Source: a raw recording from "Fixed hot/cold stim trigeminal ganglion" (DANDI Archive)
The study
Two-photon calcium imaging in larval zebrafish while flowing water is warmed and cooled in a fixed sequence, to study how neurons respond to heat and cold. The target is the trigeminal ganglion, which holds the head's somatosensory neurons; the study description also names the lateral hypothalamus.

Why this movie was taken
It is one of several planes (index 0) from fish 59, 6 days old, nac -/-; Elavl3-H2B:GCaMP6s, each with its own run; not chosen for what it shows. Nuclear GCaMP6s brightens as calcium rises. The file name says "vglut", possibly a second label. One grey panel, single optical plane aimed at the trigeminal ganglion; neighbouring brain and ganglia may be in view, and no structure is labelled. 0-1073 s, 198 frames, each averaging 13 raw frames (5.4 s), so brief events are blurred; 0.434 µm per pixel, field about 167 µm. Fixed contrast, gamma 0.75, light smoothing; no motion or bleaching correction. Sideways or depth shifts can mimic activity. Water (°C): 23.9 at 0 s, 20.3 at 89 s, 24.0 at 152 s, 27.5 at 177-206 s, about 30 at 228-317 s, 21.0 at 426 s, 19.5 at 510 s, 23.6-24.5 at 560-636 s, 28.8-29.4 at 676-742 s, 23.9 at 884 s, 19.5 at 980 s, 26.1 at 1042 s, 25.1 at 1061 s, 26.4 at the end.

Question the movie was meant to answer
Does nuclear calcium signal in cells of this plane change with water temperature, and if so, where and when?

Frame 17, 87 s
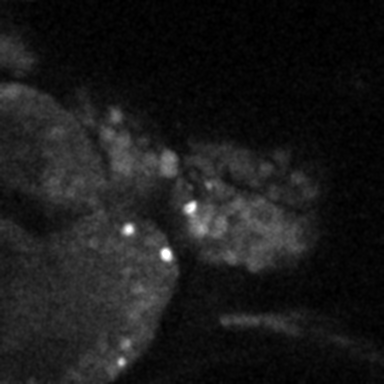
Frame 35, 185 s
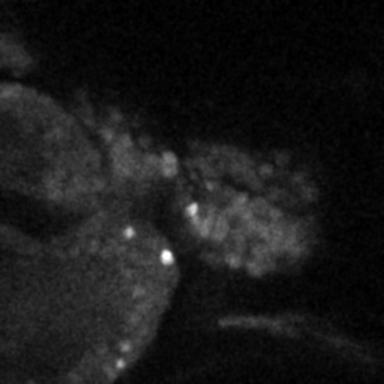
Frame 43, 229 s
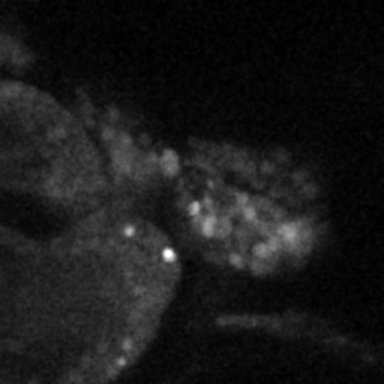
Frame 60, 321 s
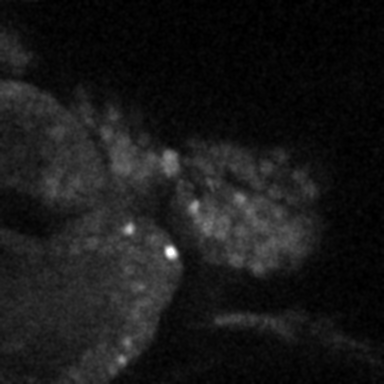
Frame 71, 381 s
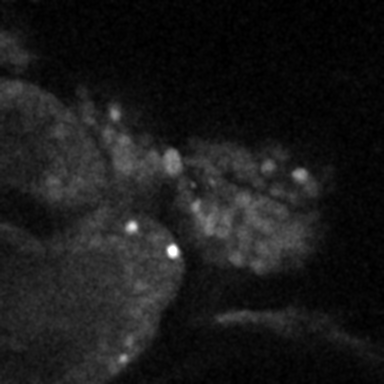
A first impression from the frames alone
Steady heat produces a train of brief shared bouts instead of a maintained response. Nuclear GCaMP6s in the same small group rises together at 191, 202, 218, 229, 251, 261, 278, 289, 305 and 327 s and returns to or near baseline between flares, although the water is near 30 °C from 228 to 317 s. Flickering returns in the second heat period. Primary sensory neurons are not known to drive one another strongly, so the synchrony needs a shared drive: heat-evoked struggles exciting touch endings, co-excited skin (for example keratinocytes), or small unrecorded temperature pulses in the flow. Most other ganglion nuclei stay dim, so this is a fixed, sparse ensemble. The apparent 10-17 s spacing is only two to three averaged frames, so the true rhythm is unresolved.

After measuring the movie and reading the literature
Warm water brings synchronized bursts in head sensory neurons
When the water around zebrafish larvae was warm, one patch of sensory neurons beside the brain repeatedly lit up together for a few seconds and then dimmed; small tissue movements often came with the bursts, but whether movement causes them is untested.

What cannot be settled comes first. There is no tail record, paralysis, constant-temperature control, fast thermistor or un-averaged frame, so the cause of the flares is untested. In the main movie's steady-warmth frames, tissue displacement at flares is not significantly greater than in quiet frames (p 0.20).

The observation itself holds. In warm water a small group of nuclei in the lower ganglion brightens together for about one 5.4 s frame and falls back towards baseline. Ten of ten listed flares are present, two of them weak, with earlier ones from 158 s and a second series at 648-746 s. Four other ROIs follow the distal nucleus (r 0.72-0.89), one about 36 µm away; quiet ganglion tissue and brain do not. A quiet ROI in the same ganglion stays flat at 17 of 17 flares, so shifts of the tissue did not produce them. Averaging 13 raw frames cannot create the brightening or its heat bias, but it could merge staggered bursts into apparent synchrony and it hides any rhythm.

A lateral patch in the same ganglion flares in six of six movies, from three fish. Of 86 flares, 69 fall at 27 °C or above and one below 22 °C. The same detector finds 12 of 45 upper-cluster events below 22 °C, so cold events are not missed. Participation varies; one elongated nucleus holds a maintained signal, and in plane 1 the patch stays partly raised.

Displacement of the brain, measured without the ganglion, exceeds the quiet-warm median at 64 of 71 warm flares, and its mean is higher at flares in six of six movies. Restricted to steady warmth, four of six movies remain significant. Flares are not aligned across four planes of fish 59. This favours heat-evoked struggles exciting mechanosensory afferents, at about even odds. Against it, only 7 of 18 equally strong displacements below 26 °C had a flare, and flare size hardly follows displacement (rho 0.09). Heat-gated skin or efferent drive, unrecorded flow pulses, and bursts that trigger movement remain open. That this is the anterior lateral line/facial complex rather than the trigeminal ganglion is inferred from position.

The dataset record reports no result. The nearest paper opened, PMC10423815, describes transients in these ganglia in paralysed larvae; PMC8530527 describes swimming-related lateral line feedback. What is left as new, as far as I searched, is the warm-biased synchronous patch. Warm-selective cells in this dataset should be checked against movement before being called thermosensory.

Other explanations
(1) Heat-gated synchronous drive from skin or efferents, with or without movement. For: 82 of 86 flares at 25 °C or above and only 7 of 18 strong cool displacements with a flare. Against: 64 of 71 warm flares come with above-median displacement. About 15%.
(2) Unrecorded pulses in flow or temperature (pump, valve, bubbles). For: irregular pulses would fit, could also move tissue, and no fast probe exists. Against: no alignment across four planes of fish 59 (mean r -0.01, p 0.56; second period 0.10, p 0.12), which excludes only programme-locked pulses. About 14%.
(3) Sensory bursts come first and trigger movement. Same co-occurrence; lead and lag cannot be tested at 5.4 s. About 12%.
(4) Direct thermosensory coding. For: rate rises with temperature; raised plateau in plane 1 (median 0.41). Against: troughs near baseline in steady warmth, and 4 flares of 86 below 25 °C. About 7%.
(5) Imaging artefact. Against: stable neighbours at 17 of 17 flares and recurrence in 6 of 6 movies. About 1%.

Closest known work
Nearest opened: PMC10423815 (passages only), calcium responses of larval anterior lateral line, trigeminal and auditory ganglia to touch and sound; it reports strong, unexplained spontaneous trigeminal transients in paralysed larvae and places the trigeminal ganglion close to the anterior lateral line ganglion. Same: cranial afferents with brief transients. Differs: paralysed and not a temperature study; no heat-gated synchronous ensemble in the passages read. Left as new: the warm-biased synchronous patch.
PMC8530527 (opened, passages only): lateral line reafference during swimming persists despite corollary discharge. Same: proposed mechanism. Differs: afferent recordings and modelling, no heat in the passages read.
PMC6947483 (opened, passages only): motor activity suppresses hair cells tuned to forward motion and spares the other polarity. Differs: fictive swimming, mainly posterior lateral line; partly against.
PMC5985529 (Haesemeyer 2018, heat-evoked swimming): tried, not in the collection; known only by title.

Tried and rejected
Displacement on globally registered frames (p<0.05 in 3 of 6 movies) was rejected because registration included the flaring ganglion; repeated on unregistered, brain-only frames. A robust-threshold search for cool-water motion found frames only in fish 79 (two of three flared); replaced by the warm-threshold count, 7 of 18 with a flare. Steady-warmth-only test: not significant in main (p 0.20) and plane 4 (p 0.29), significant in 4 of 6. Circular-shift test of flare size against motion: weak (pooled p 0.025 on unregistered frames). Displacement at a frame is measured against its two neighbours, so a jump leaks into adjacent frames and the order of flare and movement is unresolved. Rejected: regular rhythm, flares locked to the programme across planes, whole-plane depth shift.

